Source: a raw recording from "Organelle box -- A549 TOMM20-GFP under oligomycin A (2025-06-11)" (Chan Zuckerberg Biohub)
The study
Live A549 human lung adenocarcinoma cells, GFP-tagged at the endogenous TOMM20, were given oligomycin A (0.5 or 5 µM), which blocks mitochondrial ATP synthase, or the vehicle DMSO. Imaging began about 3 h or 21 h after treatment, with nine fields per condition.

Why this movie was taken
It is one field of the uninfected, 0.5 µM oligomycin A, 21 h condition, part of a collection pairing organelle markers with brightfield and a nuclear stain. It was not chosen for what it shows. Top left: TOMM20-GFP (mitochondrial outer membrane). Top right: brightfield, one plane. Bottom left: nuclear stain. Bottom right: merge, GFP green and nuclei magenta. Spinning-disk confocal, 0.349 µm per pixel. Only three frames, at 21, 22 and 23 h after treatment, so cells can move, divide or detach unseen between them. GFP is a maximum projection that may not span the whole cell depth. Fluorescence is reduced in size and shown with gamma 0.7 at fixed contrast; bright parts can saturate. Bleaching, drift and focus are uncorrected. Fields of one well may overlap and are not independent replicates.

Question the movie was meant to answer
What do the mitochondria, nuclei and cells look like at this dose and time, and does anything change over the three frames?

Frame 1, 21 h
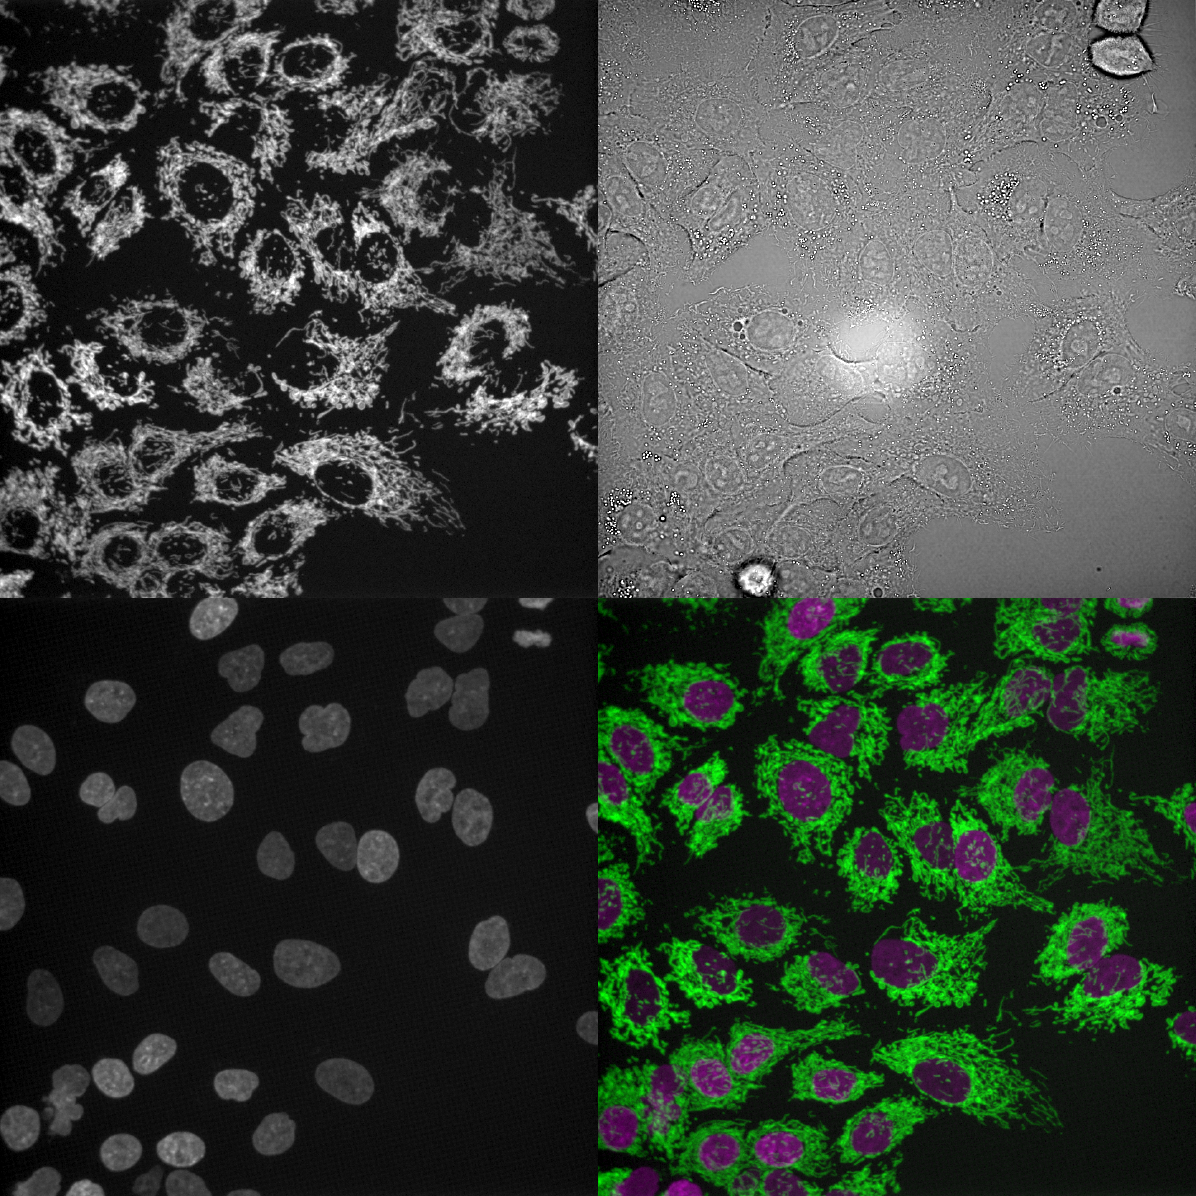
A549 cells are lung adenocarcinoma cells that make ATP by glycolysis as well as in mitochondria. Normally, respiration pumps protons out of the matrix and ATP synthase lets them back in to make ATP. Oligomycin A blocks the synthase's proton channel, so respiration slows and cells must lean on glycolysis. TOMM20, an outer-membrane import receptor, reports mitochondrial shape here, not membrane potential or ATP. The experiment asks how mitochondria, nuclei and cells cope with the block.

After 21 h, most cells remain spread and attached, with intact nuclei and visible nucleoli, so this dose has not caused wholesale death; glycolysis probably sustains them. Their mitochondria crowd around the nuclei as dense networks of tubules mixed with short, curled and ring-like pieces. Some cells still extend long filaments into their edges, so fragmentation is not universal. At the upper right, two rounded, touching cells hold compact, parallel chromatin bars, probably sister sets late in division, so mitosis still occurs. Several nuclei are lobed, and granules or vesicles, possibly lipid droplets, cluster in some cells. One bright, rounded cell at the lower edge may be detaching or dying. A DMSO field of the same age also shows perinuclear tubule networks, lobed nuclei and clustered vesicles, and its mitochondria are no longer than these. The swollen, ring-like mitochondria stand out more in this drug-treated well, so they are the likelier trace of oligomycin, though single fields cannot prove it.

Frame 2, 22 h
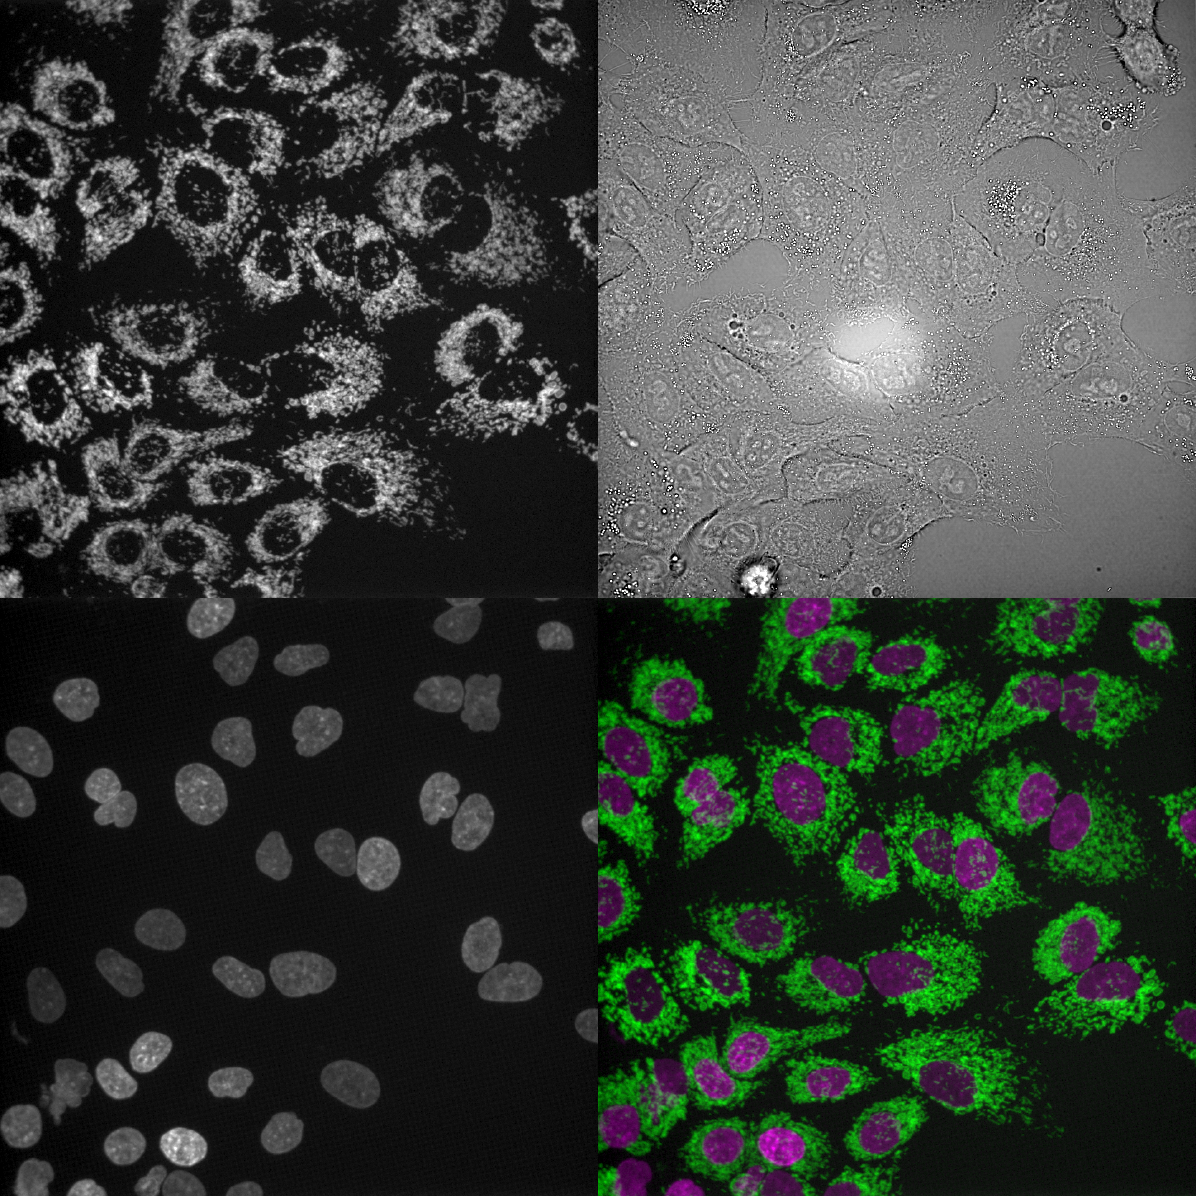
The mitochondrial network breaks up across nearly the whole field within this hour. Cells that held long TOMM20-marked filaments, including the large spread cell at the lower edge of the group, now hold short rods, dots and small rings, and the mean connected length falls from about 5.8 to 4.1 µm. Fission has probably outpaced fusion, although in cells given an uncoupler tubules can also shorten into ring-like globules without fission (PMC5762872). Oligomycin can make cells cut the fusion protein OPA1, but in RPE1 cells only when they rely on respiration, not on glycolysis (PMC4021475); neither OPA1 nor DRP1 is measured here. Fields given DMSO, and fields treated for only 3 h, also shorten their mitochondria after their first image. The trigger is therefore probably a shared stress, such as light, dye or a shift in medium or temperature, and not 22 h of drug. Break-up looks more complete here than in the matched DMSO field, so oligomycin may worsen it. Defocus does not explain it, because fine detail stays sharp.

Most cells stay spread and their interphase nuclei keep their shape, so fragmentation is not general death. A few borders already draw back and thicken. Nuclear stain rises about 1.2-fold in most cells and more in one lower nucleus. In the visible upper-right daughter, the chromatin bar has opened into a small rounded nucleus as the cell begins to flatten, supporting the earlier reading of late mitosis.

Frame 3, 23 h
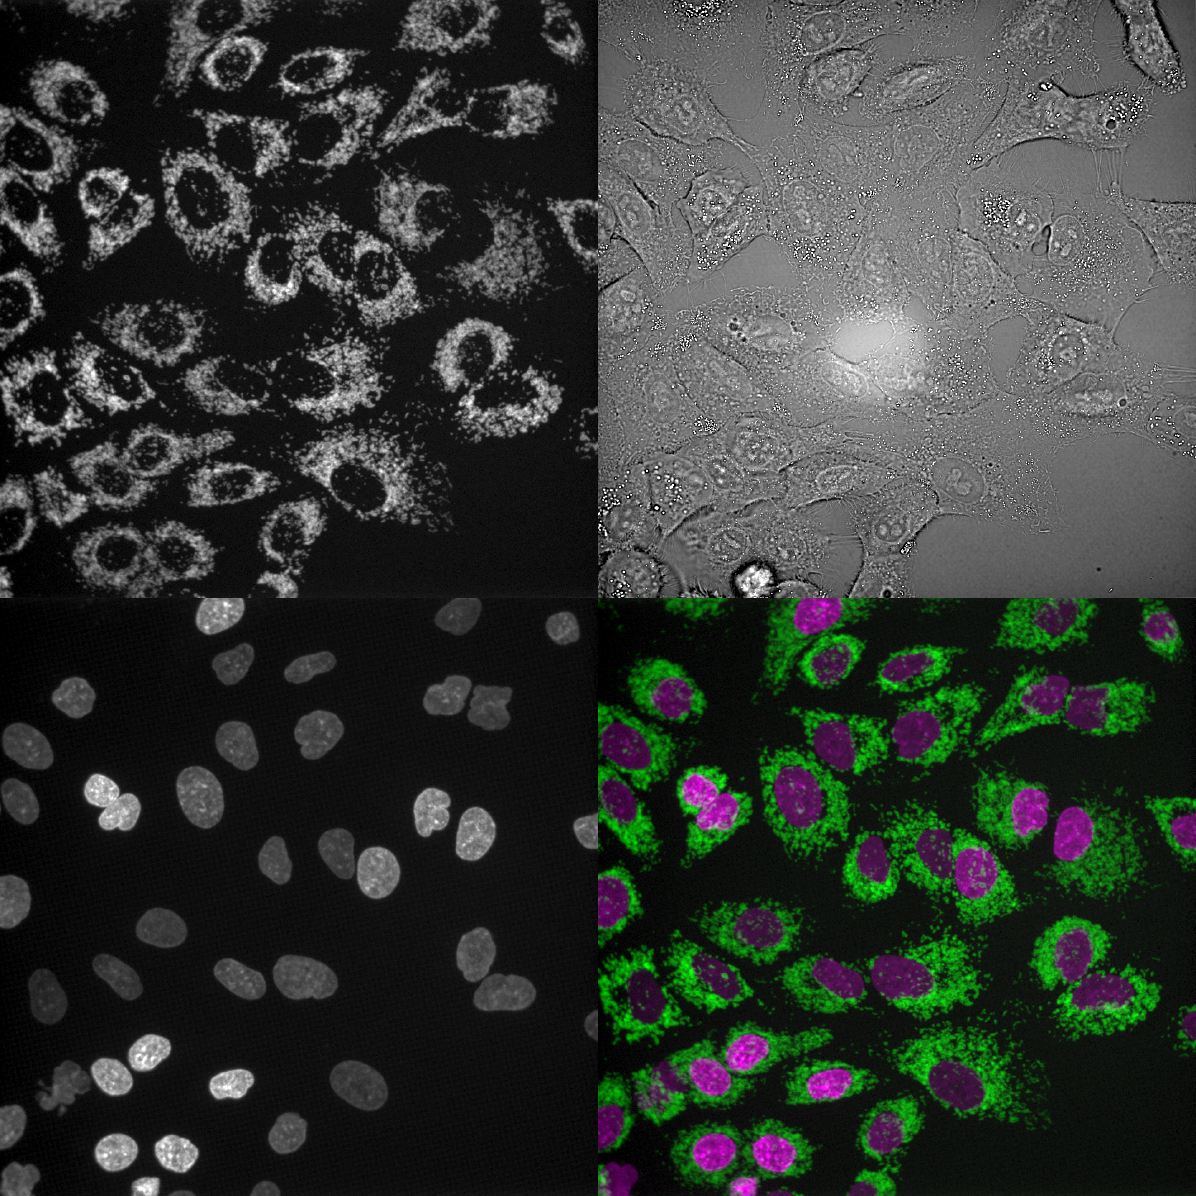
More cells now pull in their edges, while their mitochondria stay fragmented. Several borders have drawn back, leaving thin retraction fibres beside the cells at the right and lower edges, and cells near the top look thicker and sharper-edged. The contraction probably reflects weakened adhesion or stronger actomyosin pull under stress, although ordinary migration also leaves such fibres. TOMM20 still marks short rods, dots and rings, so the network has not re-fused within an hour.

About a third of the nuclei now hold markedly more stain, most of them roughly two to three times their 21 h level, including the touching pair at left, while neighbours stay dim. Their areas stay within about 12% of the 21 h values, so dye has accumulated and chromatin has not simply compacted. The change is too large and fast for DNA synthesis, and probably reflects greater dye entry or weaker efflux. A549 cultures do vary from cell to cell in ABCG2-driven export of Hoechst-type dyes (PMC5113006), but neither transport nor ATP is measured. Vehicle fields brighten their nuclei by the third image too, and one of them contracts strongly, so neither change requires oligomycin; repeated imaging, the dye or handling is a likelier common cause. The upper-right daughter keeps elongating and spreading.

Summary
A549 cells can make ATP by glycolysis when oligomycin blocks mitochondrial ATP synthase, which probably explains why most remain attached with intact nuclei after 21 h. TOMM20 reports the shape of their mitochondria, set largely by the balance of fusion and fission, but not membrane potential or ATP.

At 21 h, dense perinuclear networks mix with curled and ring-like pieces, and some cells extend long filaments to their edges. By 22 h, mitochondria across nearly the whole field have become short rods, dots and small rings, so fission has probably outpaced fusion. At 23 h they remain fragmented. A few borders draw back at 22 h and more at 23 h, leaving retraction fibres. About a third of nuclei hold markedly more stain by 23 h, most of them two to three times as much.

Mitosis can still finish: condensed chromatin in the upper-right pair at 21 h gives way to a rounded nucleus in the visible daughter at 22 h, and that cell is longer at 23 h. The round, bright cell at the lower edge persists throughout. A nucleus lying at it folds and then brightens, so it may be dying, unless that nucleus belongs to a neighbour.

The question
The movie answers the question partly. All three frames show mostly attached cells with intact interphase nuclei, some of them lobed, so this field shows no wholesale death. The cells do change: mitochondria fragment between 21 and 22 h, and edge retraction and nuclear brightening are clearest at 23 h.

These changes do not need oligomycin. Mitochondria shorten after the first image in DMSO fields and in fields treated for only 3 h, and DMSO nuclei brighten by the third image. The changes therefore follow the start of imaging more closely than drug age, although shared handling or temperature could also act. Fragmentation looks more complete here and in a sister field than in the matched DMSO field, so oligomycin may sensitise mitochondria. The 21 h frame is the best view of this dose before repeated imaging. Few fields were compared, so differences between conditions remain tentative.

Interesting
1. Mitochondria fragment almost together within an hour, their mean connected length falling from about 5.8 to 4.1 µm; the matched DMSO field falls from 4.9 to 4.1 µm. Light, dye or handling stress, perhaps worsened by oligomycin, could tip them toward fission. I am confident of the fragmentation and that it occurs without drug, not of its cause. Compare fields first imaged at 23 h, omit the nuclear dye, vary light dose, and measure OPA1 cleavage and DRP1 recruitment.

2. Some nuclei brighten strongly while neighbours stay dim, and one lower nucleus is already much brighter at 22 h. Nuclear area hardly changes in these cells, so dye entry, efflux or chromatin accessibility probably differs between cells. DMSO fields do the same, which weakens an oligomycin energy shortfall as the explanation. The brightening is clear; its mechanism is a guess. Inhibit ABCG2, measure ATP in single cells, and add an impermeant dye to check membrane integrity.

3. Several nuclei are lobed, and one at lower left stays ragged with projecting pieces in all three frames. Lobed nuclei also occur in the DMSO field and precede the fragmentation, so earlier faulty division or ordinary A549 variability is more likely than a drug effect; overlapping nuclei could mimic some. My confidence is moderate. Count their frequency across DMSO and drug fields, stain lamin and centromeres, and track divisions from before treatment.

